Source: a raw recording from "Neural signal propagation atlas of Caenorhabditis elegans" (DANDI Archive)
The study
The authors activate single head neurons of immobilized, awake C. elegans one at a time with a cell-sized two-photon spot, usually about every 30 s, image calcium across the head, and compare signal propagation with the anatomical wiring.

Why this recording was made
It is one of many collected for the atlas, not chosen for what it shows. Worm 27 is an L4 larva, wild-type background (AML462), expressing nuclear GCaMP6s (brighter = more calcium) and the light-activated actuator GUR-3/PRDX-2 throughout its neurons. Left: fluorescence. Right: change relative to the first 7 s (orange up, blue down, saturating at ±100%, each frame averaged with the one before). Clip 0 to 58.99 s, 119 frames, 2 volumes/s; spatial scale not recorded. Pulses: OLQVR, 7.7 to 8.2 s (position not marked); RIR, 38.4 to 38.9 s (ring at 63% from left, 47% from top of each panel, drawn from 3 s before, red during the pulse). Each frame is a maximum projection of about 25 planes, so depth is lost and nuclei may overlap. Motion and bleaching are uncorrected; movement gives paired orange and blue edges, and a flash only during a pulse may be laser artefact. The picture may be rotated or mirrored.

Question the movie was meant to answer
Does calcium change in the targeted neuron or in other neurons after each pulse, and if so where, when and in which direction?

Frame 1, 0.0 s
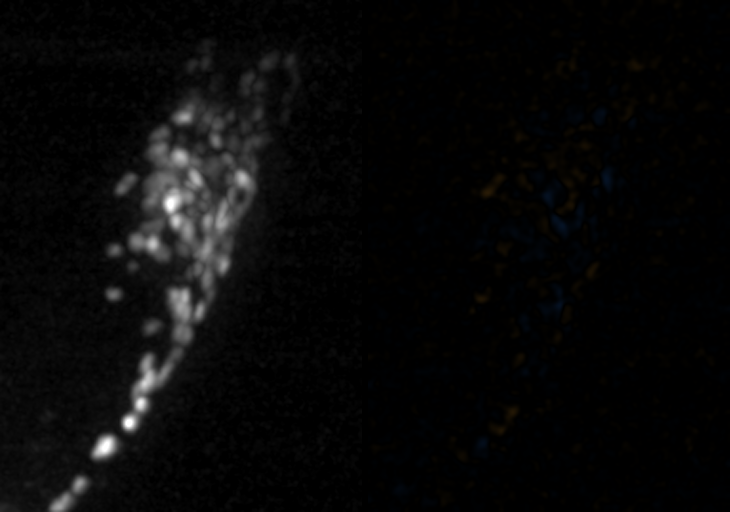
The worm's head nervous system is in its resting, pre-stimulus state, with each spot a neuronal nucleus reporting calcium through GCaMP6s. The crowded nuclei are the head ganglia, whose neurites meet in the unlabelled nerve ring. Nuclei thin out toward what is probably the nose, while the single-file chain leaving the cluster is probably the retrovesicular ganglion continuing into the ventral cord's motor neurons. This would make the cluster's edge in line with the chain ventral.

Worm neurons mostly signal with graded voltage changes that open calcium channels, and they influence one another through chemical synapses, gap junctions and diffusing neuropeptides. Light acting on GUR-3/PRDX-2 should depolarize a chosen cell; any calcium change elsewhere then tests how that signal spreads. The first target, OLQVR, is a mechanosensory neuron of the nose; the second, RIR, is a ring interneuron. Nuclear calcium follows cytoplasmic calcium with some delay, and GCaMP6s decays over seconds, so brief events will look smoothed.

Calcium now sits close to its early average: deviations are faint, mixed in sign and scattered, and some lie side by side, as slight movement would produce. Brightness differs widely between nuclei, but that mixes reporter expression with resting calcium, so bright cells are not necessarily active.

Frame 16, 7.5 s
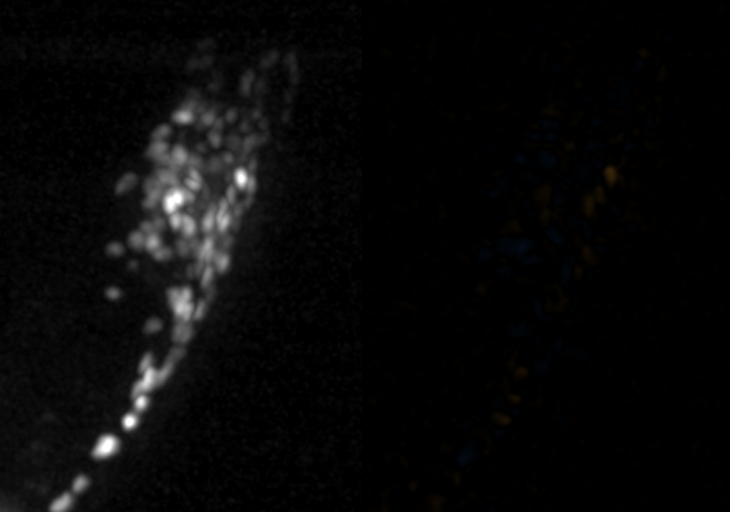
The head network stays near its resting state up to the first pulse, with only small, spontaneous-looking fluctuations and no coordinated rise across the ganglia. The clearest candidate is a bright nucleus at the presumed ventral edge of the cluster. It began below its early average, was slightly above it by 6 s and is brighter still at 7.5 s. This rise started before OLQVR was illuminated, so the pulse cannot have caused its beginning. It may be ongoing activity, since unstimulated neurons in awake worms are known to drift and fluctuate, but a small tissue shift could also contribute.

A group of nuclei near the middle of the cluster brightened at 4 s, then fell back and is slightly dim now. Because it came and went while other parts of the head shifted slightly, movement is as likely as calcium. Any response to OLQVR must stand out from this background, and the ventral-edge nucleus should not be counted as a follower just because it keeps rising.

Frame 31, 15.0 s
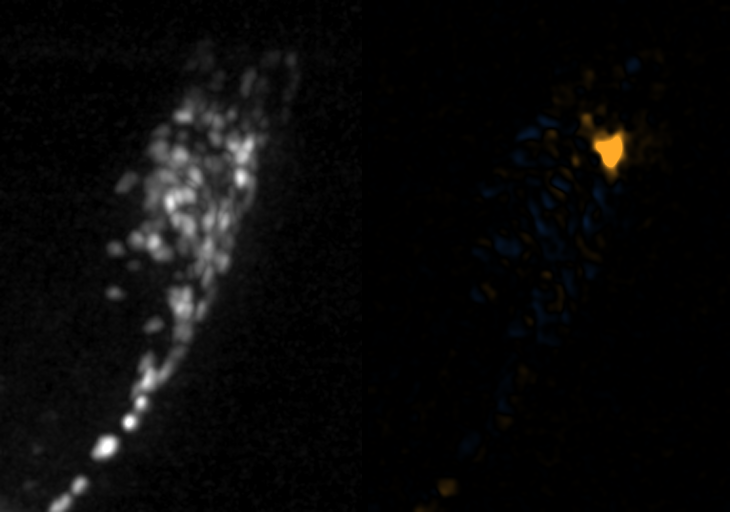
A neuron at the presumed ventral edge, toward the nose, undergoes a large, slow calcium rise after the OLQVR pulse. Scattered laser light appears only in the 8 s volume and is brightest almost exactly over this site, so the spot was probably aimed here and OLQVR is the likeliest identity, though not proven in such a crowd. The nucleus is back at baseline at 9 s, raised by about half at 10 s, doubled by 11 s and more than five times its starting level by 15 s. Growth for seconds after the light ended rules out a laser flash and suggests sustained calcium entry through slow GUR-3/PRDX-2 depolarization, smoothed by nuclear delay. Two adjoining bodies, one toward the nose and one inward, follow within about a second and reach nearly four times. They could be neighbours caught by the edge of the spot, or cells coupled to the target; in another worm of this dataset, an OLQVR pulse also raised several nuclei around the aim.

This is not the ventral-edge nucleus noted earlier; that one lies just behind it, and its small rise did not build. A weaker increase slightly noseward and inward may be another neuron or spillover. The faint mottled decreases elsewhere have paired edges, fitting movement and bleaching better than widespread inhibition.

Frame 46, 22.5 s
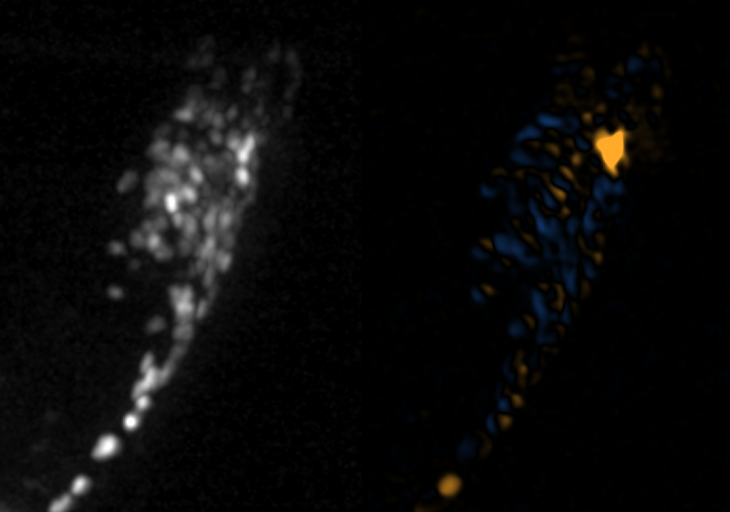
The neuron at the presumed ventral edge, probably OLQVR, holds its calcium high instead of recovering, on a plateau of about six to seven times its starting level from 16 to 22.5 s, more than 14 s after the pulse. GCaMP6s decay alone would probably not keep it there for so long, so calcium entry is probably continuing. Slow shutdown of GUR-3/PRDX-2 signalling could do this, as could a self-sustaining depolarized state, since some worm neurons are bistable [PMC10980225]. The adjoining body toward the nose peaks near 17 s and has begun to slip, while the inward one stays near four times, so these are probably separate cells. The weaker signal further noseward does not build with them, giving little support for a follower there.

A nucleus far back in the ventral cord chain, probably a motor neuron, also brightens, to about 1.8 times. Its increase is round and without a paired decrease, favouring calcium, but it was already beginning by 15 s and lies far from the aim, so spontaneous activity is as likely as propagation. Elsewhere the paired edges strengthen, including on isolated nuclei, showing that the head is drifting; the intervening decreases cannot be read as inhibition.

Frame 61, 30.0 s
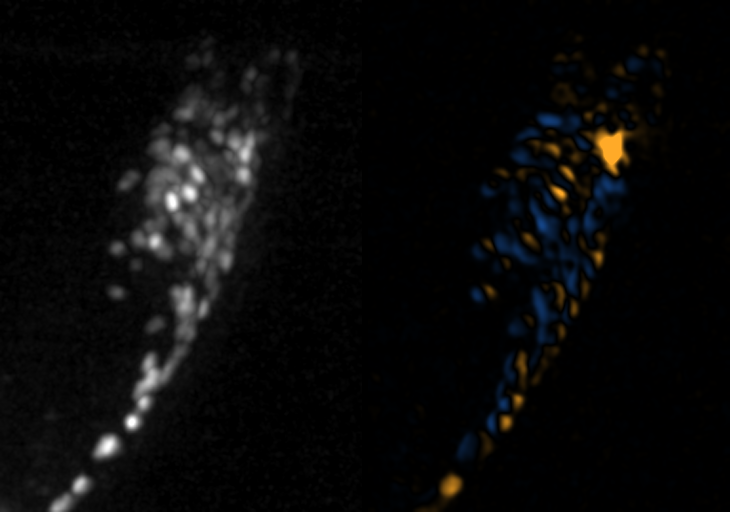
The strongly active neuron at the presumed ventral edge, probably OLQVR, stays at about five to six and a half times its starting level until roughly 28 s and is near five times at 30 s, about 22 s after the pulse. Such persistence again points to continuing calcium entry rather than slow GCaMP6s decay. Recovery has begun in its surroundings, however: the adjoining body toward the nose has fallen from more than four times to under three. The brief dip of the main nucleus at 24 to 25 s reverses by 27 s, so it is not the start of its recovery.

During that dip, several nuclei deep in the cluster brighten together, notably one near its middle and another farther back, then dim by 26 to 27.5 s. Shared, reversible changes in opposite directions suggest brief tissue movement or altered depth sampling. The middle one also stays raised between these jumps, having climbed since about 20 s to nearly twice its starting level, but the nucleus beside it dims, so slow depth drift could contribute. Beginning some 12 s after the pulse, it is weak evidence for a late follower of OLQVR.

The ventral cord nucleus stays elevated, reaching about twice its starting level near 26 s. It probably carries a real calcium increase, but the dip before this matches the shared fluctuation, so its smaller variations should not be read as bursts.

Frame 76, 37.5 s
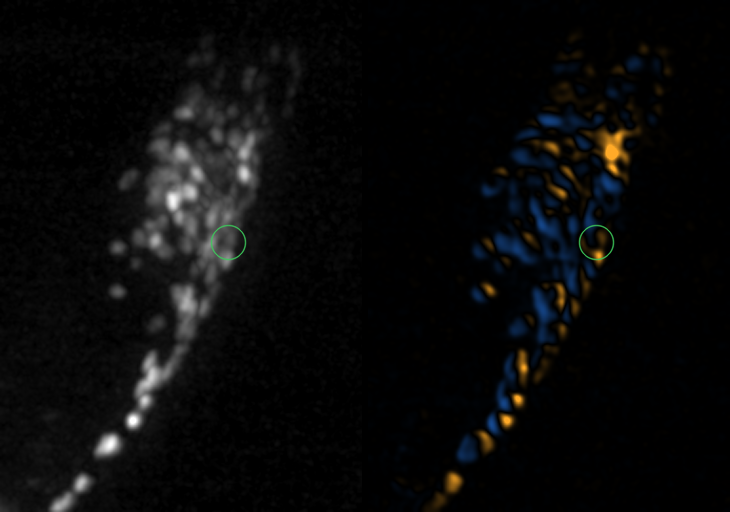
The strongly active neuron at the presumed ventral edge, probably OLQVR, is now steadily losing calcium. Its decline, begun just before 30 s, brings the nucleus from about five to about four times its starting level, so that by 37 s roughly half of the peak increase is gone, and both adjoining bodies fall too, to a little over twice. The loss continues through the fluctuations of the middle nuclei, so the same tissue shift is a poor explanation. Calcium entry has probably slackened, letting pumps clear the nucleus, nearly 30 s after the OLQVR pulse.

The raised middle nucleus peaks around 31 to 32.5 s at about twice its starting level, then fluctuates downward. With no timing link to the pulse, it fits spontaneous activity mixed with movement better than a delayed response to OLQVR.

RIR has not yet been illuminated. Its marked site lies at the presumed ventral edge, consistent with a ventral RIR cell body. Once the drift of the head is allowed for, the nucleus within the marked site and the one at its rear margin are both close to their starting levels; the faint increase there comes from nuclei having moved by a fraction of their width. RIR therefore enters its pulse from a quiet baseline.

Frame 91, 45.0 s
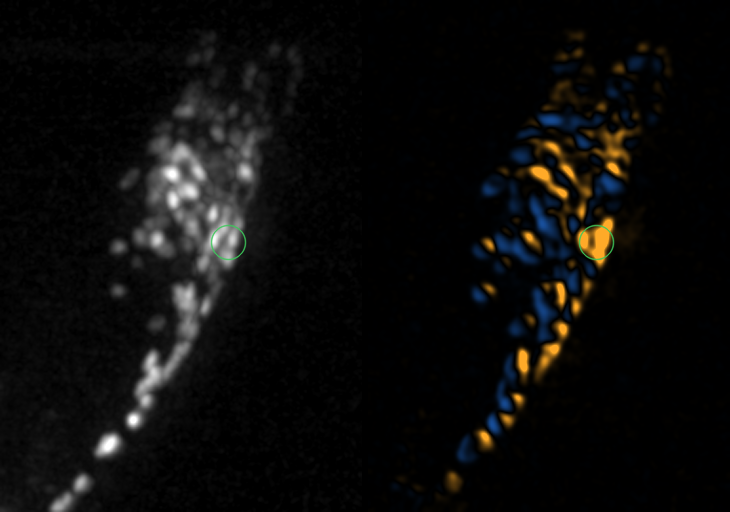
RIR's marked site undergoes a large, delayed calcium rise after its pulse, and other neurons begin to join it. The bright plume spilling outside the head during illumination is laser artefact, gone by 40 s. A nucleus on the ventral side of the aim, where the laser light was brightest, is probably RIR: only slightly raised until 41 s, it is doubled by 42.5 s and above three times its pre-pulse level by 45 s. As after the first pulse, this lag of seconds fits slow GUR-3/PRDX-2 depolarization and delayed nuclear calcium. The nuclei on the inner, rear and noseward sides of the aim rise about half a second to a second later; the noseward one has tripled by 45 s. Drift is far too small to produce these changes.

A middle-cluster nucleus, well beyond the laser light, rises almost in step with RIR's site from about 41 s and reaches about two and a half times by 44 to 45 s. It had been steady throughout the movie until the pulse, unlike the fluctuating nucleus beside it, so it is a strong candidate for a fast follower. Farther back along the presumed ventral edge, another neuron starts about 43 s and has doubled by 45 s, a lag of about two and a half seconds that suits propagation.

The previously active noseward neuron keeps falling, to between two and three times its starting level, so its recovery was under way before RIR's pulse.

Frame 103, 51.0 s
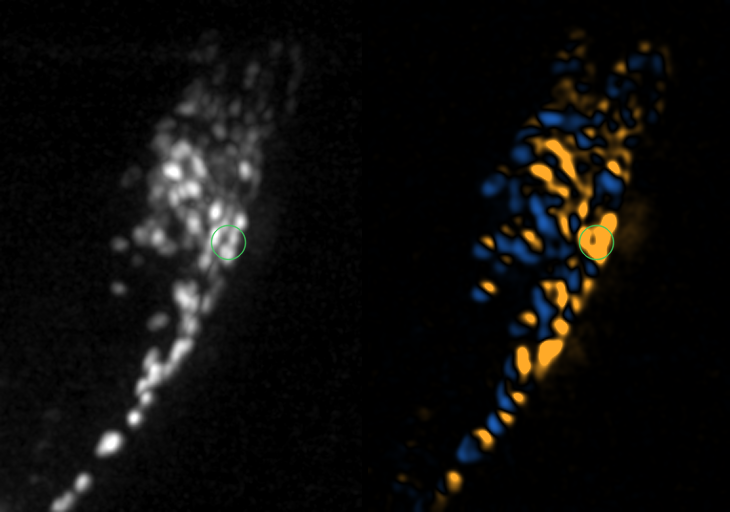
RIR's targeted site keeps its calcium high, and more neurons are recruited around it and elsewhere in the head. The nucleus at the aim reaches about three and a half times its pre-pulse level by 47 s and holds, so calcium entry probably continues about 12 s after the light ended. The apparent growth of the active region comes from separate neighbours: the noseward one climbs to more than five times by 48 s, and the rear one about doubles. These could be driven by RIR or have been caught directly by the edge of the light spot. Faint haze outside the head here is probably scattered light from these bright nuclei.

The neuron or neurons farther back along the presumed ventral edge, probably in the retrovesicular ganglion, strengthen from about twice at 45 s to about four times by 51 s, too far from the aim for direct stimulation to be likely. The middle-cluster nucleus that rose with RIR plateaus near two and a half to three times, while others nearby are still climbing. About a quarter of the resolved nuclei are now at least half as bright again as before the pulse, whereas none changed that much over the preceding quiet seconds. Such broad, staggered recruitment suggests a network response, although a spontaneous switch of brain state at this moment cannot be excluded from one pulse.

The earlier noseward neuron continues towards baseline, now below twice its starting level.

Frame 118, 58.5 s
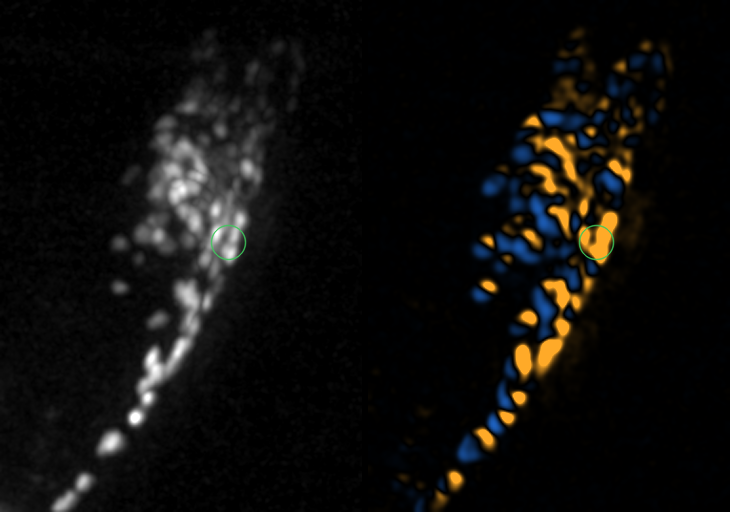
RIR's targeted site stays strongly active, with its main nucleus still above three times its pre-pulse level at 58.5 s, about 20 s after the pulse. The inner, rear and noseward neighbours also remain high, so there is no clear recovery. The gap that opens inside the site from about 55 s is the dark space between separate nuclei, already visible before they brightened and exposed more as the head drifts, rather than a cell losing calcium.

The best follower candidate, farther back along the presumed ventral edge, holds about four times its pre-pulse level, and the nucleus beside it is still rising. Persistent excitation there fits continuing drive from RIR or its own sustained depolarization, but one pulse cannot separate these from coincidence.

Recruitment also continues late: an isolated nucleus away from the ventral chain, dim before the pulse, has doubled by 54 s, and being isolated it cannot be brightened by an overlapping neighbour. Meanwhile the middle-cluster nucleus that rose with RIR falls from about two and a half times to under twice after 55 s, while others nearby stay raised. The active neurons therefore differ in both onset and duration and do not follow RIR's site as a unit. The decreases elsewhere keep their paired edges, giving no clear evidence of inhibition.

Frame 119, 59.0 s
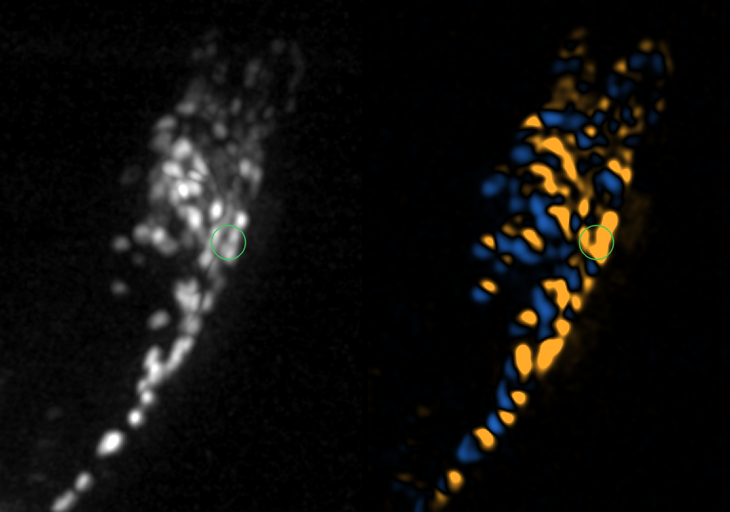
RIR's targeted site and the best follower candidate farther back both end the movie with calcium still high, above three times and near four times their pre-pulse levels, so neither recovery is seen. In the last half second the inner and rear nuclei at the site dim by about a fifth, while middle-cluster nuclei and the site's noseward neighbour brighten by about as much or more; RIR's main nucleus and the follower hardly change. Nuclear GCaMP6s would hardly fall and rise this sharply in so many cells at once, and the same groups have moved in opposition throughout the movie, so a small tissue shift or altered depth sampling is likelier than a coordinated change in activity.

This shift adds to the slower events without explaining them: the middle-cluster nucleus that rose with RIR had been falling for several seconds before this jump. What stands is a slow, sustained rise at RIR's site, one middle-cluster nucleus rising almost with it, and a later rise farther back, suggestive of propagation but not proof from one pulse.

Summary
C. elegans head neurons influence one another through graded potentials, chemical synapses, gap junctions and neuropeptides; here nuclear GCaMP6s reports the resulting calcium, smoothed and delayed. Before 7.7 s the head showed only small, mixed fluctuations. After the OLQVR pulse, a noseward neuron at the presumed ventral edge, lying where the laser light scattered most, rose from about 10 s, doubled by 11 s, reached six to seven times by 16 s, declined from just before 30 s and was below twice by 51 s. After the RIR pulse at 38.4 s, a nucleus at the targeted site doubled by 42.5 s and exceeded three times by 45 s. A middle-cluster nucleus, steady until then, rose almost in step with it. Neurons farther back, probably in the retrovesicular ganglion, began about 43 s, doubled by 45 s and reached four times by 51 s. RIR's site and these neurons stayed high to the end. Slow, lasting calcium entry through GUR-3/PRDX-2 depolarization probably explains the targeted responses. By about 50 s roughly a quarter of the resolved nuclei had risen by half or more. Drift increasingly produced paired edges across the head.

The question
Yes for the targeted sites, and probably for other neurons after RIR. RIR's site clearly increases, from about 41.5 s, after the laser artefact has gone (compare 37.5 and 51 s), although several adjoining nuclei rise. The noseward neuron increases after OLQVR's pulse (15 s) and sits where the scattered laser light was brightest (8 s), so it is probably OLQVR. Two candidate followers of RIR lie well beyond the light: a middle-cluster nucleus rising from about 41 s (compare 37.5 and 45 s), and neurons farther back along the presumed ventral edge, lagging by one to three seconds and persisting (51 and 59 s). RIR's nearest neighbours also increase, but might have been hit directly, as might those beside OLQVR. No distant follower of OLQVR is convincing, and no decrease establishes inhibition. Single pulses cannot exclude coincidence.

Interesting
First, the probable OLQVR stayed near its peak for over 10 s after a half-second pulse, then took more than 20 s to recover, beginning before RIR was lit. This could reflect slow actuator shutdown or a self-sustaining depolarized state. I am confident of the persistence, not its cause; voltage recording, with different pulse lengths and another actuator, would separate them.

Second, neurons joined after RIR's pulse in a staggered order: the middle-cluster nucleus almost at once, the ventral ones behind about a second and a half later, an isolated nucleus only after 49 s. This could mean synaptic, electrical or peptide transmission. Confidence in the rises is high, in propagation moderate. Repeated pulses with sham targets, cell identification, and unc-13, unc-31 or innexin mutants would test causation and route.

Third, the spread was wide: about 10 s after RIR's pulse 11 of 43 resolved nuclei had risen by at least half, against 3 of 43 after OLQVR's, none in a quiet interval, and one to five after pulses in two other worms. RIR may have tipped the network into another brain state, or a spontaneous switch may have coincided. Confidence in the breadth is fairly high, in its cause low. Motion-corrected tracking with a calcium-insensitive nuclear marker, comparing RIR pulses with long unstimulated recordings, would show whether such switches follow RIR more often than chance.

